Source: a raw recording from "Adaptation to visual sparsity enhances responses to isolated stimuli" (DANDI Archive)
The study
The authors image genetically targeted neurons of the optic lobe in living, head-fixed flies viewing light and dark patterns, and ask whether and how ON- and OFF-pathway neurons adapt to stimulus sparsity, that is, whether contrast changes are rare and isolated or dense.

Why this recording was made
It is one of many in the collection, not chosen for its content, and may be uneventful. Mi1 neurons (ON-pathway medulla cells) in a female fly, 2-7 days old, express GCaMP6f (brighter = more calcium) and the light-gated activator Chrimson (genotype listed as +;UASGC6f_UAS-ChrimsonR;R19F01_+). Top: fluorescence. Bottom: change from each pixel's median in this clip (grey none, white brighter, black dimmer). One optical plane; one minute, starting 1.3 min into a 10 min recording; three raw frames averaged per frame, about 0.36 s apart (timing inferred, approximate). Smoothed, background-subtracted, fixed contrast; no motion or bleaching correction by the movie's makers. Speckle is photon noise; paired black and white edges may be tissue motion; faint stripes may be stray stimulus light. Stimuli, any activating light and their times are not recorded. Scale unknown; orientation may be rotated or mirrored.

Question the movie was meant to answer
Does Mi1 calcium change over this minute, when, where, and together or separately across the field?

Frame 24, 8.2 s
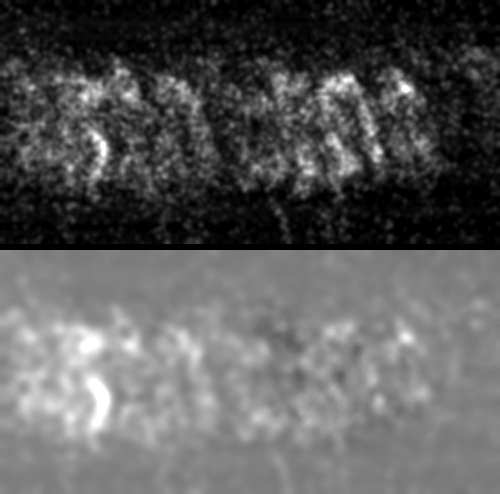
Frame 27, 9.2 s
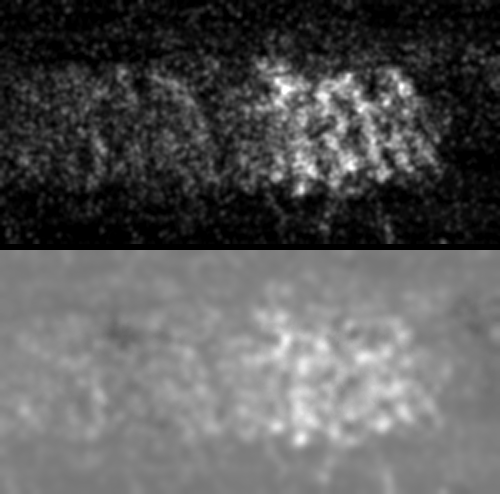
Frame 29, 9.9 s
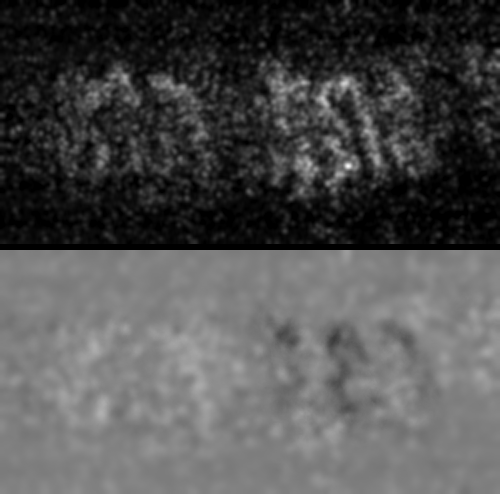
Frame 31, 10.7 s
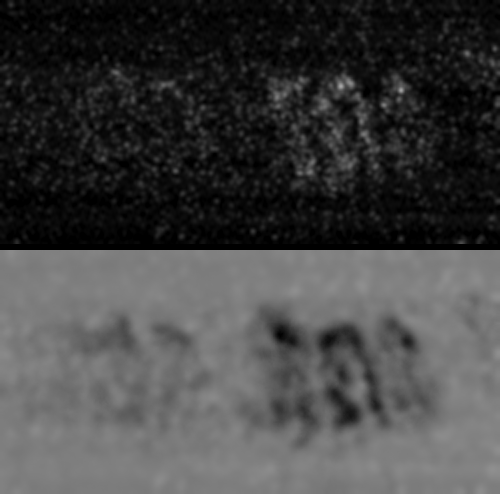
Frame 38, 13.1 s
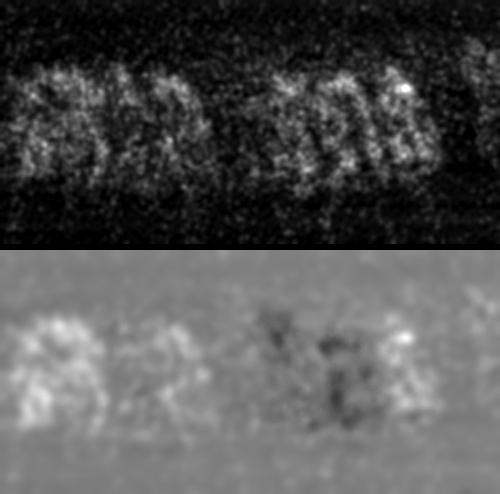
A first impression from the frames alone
Calcium peaks cross the Mi1 row in opposite directions about ten seconds apart. Seen: the peak moves from the far end (8.2 s) through the arch beside the gap (8.9 s) and the neurite-bearing group (9.2 s) to the patch (9.6 s). It later runs the other way, from the patch (17.4 s) through the group (17.8 s) to the far end (18.8 to 19.2 s). Known: Mi1 is retinotopic and responds to ON contrast. Inference: an ON feature may have crossed the visual field both ways. The background does not mention a moving stimulus, so independent flicker at different columns or a centrally generated wave also need testing. The second wave leaves the group at about 0.3 of median, a deeper trough than the mild dip at 9.9 s.

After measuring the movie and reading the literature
Activity sweeps both ways across fly visual columns
In one fly's visual brain, a row of light-sensitive relay cells peaked one after another in one direction and, about nine seconds later, in the reverse order, most likely because something bright on the screen moved one way and then the other, although the screen record is missing.

What is not tested comes first: no stimulus log or receptive-field map is supplied, so the cause of these sweeps is inferred. The source paper could not be found.

Mi1 cells repeat once per medulla column, neighbouring columns view neighbouring points in space, and Mi1 is excited by brightening (established knowledge). Something bright crossing the screen should light the columns in order, and coming back should reverse the order.

Two of the six bright events in the first 60 frames look like that. In 12 position bins, peaks advance from frame 23.0 to 28.2, and later run back from 50.0 to 54.5. The orders mirror each other (correlation -0.998) at 93 and 103 px per frame. The other four events show no order in the peak test, though some windows flag frames 1-5. Shifted and jittered bins reached 0.90-0.96. The second sweep holds for 8 to 24 bins. The first does too in a window starting at frame 24, but not in earlier windows with 12 or more bins; in the 16-bin case this is because one bin has a slightly larger earlier peak. A steepest-rise test missed the first sweep. Tissue shifts were at most 4 px, far less than the travel. One detail of the first reader fails: the trough after the first sweep (0.11) is deeper than after the second (0.34).

The other flies point to a stimulus. All three first-minute clips show peaks ordered one way near frames 101-106 and 120-127 and the other way near 146-156, the last weak in one fly. Their mean traces agree at 0.81-0.91 against a shifted maximum of 0.41, which implies a shared external schedule. Two of these flies lack Chrimson, so the activator is not needed. The two mid-recording clips have no peak-test hit, but one has a rise-order hit just above its null and a weak correlation with an early clip (0.35 against 0.31), so the absence is not clean. In the main clip, bins become less synchronous after frame 60 (0.73 to 0.27). I infer the end of an opening block of test stimuli.

The nearest paper opened, PMC13211874, images Mi1 with GCaMP6f and opens its T4/T5 recordings with ON and OFF edges in four directions. Averaging, background subtraction and raster delay cannot produce opposite orders. The sweeps are real in this clip, the moving-feature reading is likely but untested, and the result is ordinary retinotopy.

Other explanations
1) Intrinsic travelling wave, ~3%. For: no stimulus log; ordered spread. Against: mirror order at near-equal speed; 3 of 3 early clips share clock times.
2) Chrimson light, ~2%. For: the genotype carries it, and it could add row-wide events. Against: wide-field light should not sweep; sweeps also occur in the 2 clips without Chrimson (16123876, 16123736).
3) Independent flicker of columns, ~1%. For: null runs reach 0.94-0.96. Against: two sweeps at 0.99-1.0 whose bin orders are mirror images.
4) Tissue or focal shift, ~2%. For: 3-4 px shifts and a weaker template match during sweep 2; depth shifts were not measurable. Against: only 0-2 px in sweep 1, and activity moves about 100 px/frame.
5) Gaze or retinal movement over a static pattern, ~2%. For: not measured. Against: shared clock times across flies.

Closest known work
Nearest opened: PMC13211874 (passages read). Same: two-photon GCaMP6f imaging of Mi1, with calcium rising at light onset; Methods say T4/T5 recordings always began with ON and OFF edges in four directions at 20 deg/s, used to select regions of interest. Differs: that opening block is stated for T4/T5 and another dataset, and the passages show no column-by-column Mi1 sweep.
PMC6823504 (passages read): Mi1 imaged at ~13 Hz and responding to light increments; full-field flicker, so no sweep.
PMC8371135 (passages read): ON/OFF bar receptive fields of OFF-pathway medulla cells; different cells.
PMC8658541 (opened): my search words had no match.
PMC10103069 (search abstract only): retinal muscles shift receptive fields; bears on rival 5.
Left as new: nothing in principle. Ordered answers to a moving edge follow from retinotopy plus ON responses (established knowledge); only this example in this dataset remains.

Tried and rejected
Row stripes as a readout of screen light: no clear trace (SD 0.4-1.2 in frames 1-70). Ordered dimming: minima simultaneous at frame 33. Global phase correlation wrapped at frames 54-55, so a bounded search replaced it. The first half-rise scan of other movies used a rise threshold and had no null; it gave 16123876 only one fast direction and flagged slow order (span 7.8) in mid-recording 16123842. The peak scan with nulls replaced it; it found both directions in 16123876, and I report both. The rise scan in a check also flagged frames 1-2 and 111 of the main clip. Extending the other flies' event spacing to this clip was not reliable.
RAW DATA: one optical plane, so no projection is involved. Averaging three raw frames (0.36 s) and interpolating peaks limits sub-frame timing, but cannot create a 4.5-5 frame lag or reverse it. Per-frame background subtraction adds one value to the whole frame and raster delay lasts under one raw frame in a fixed direction; neither gives opposite orders. Smoothing (1 px) is far below the bin width. The one-minute excerpt could not create the sweeps, but hides what came before and how often they recur in 10 min.

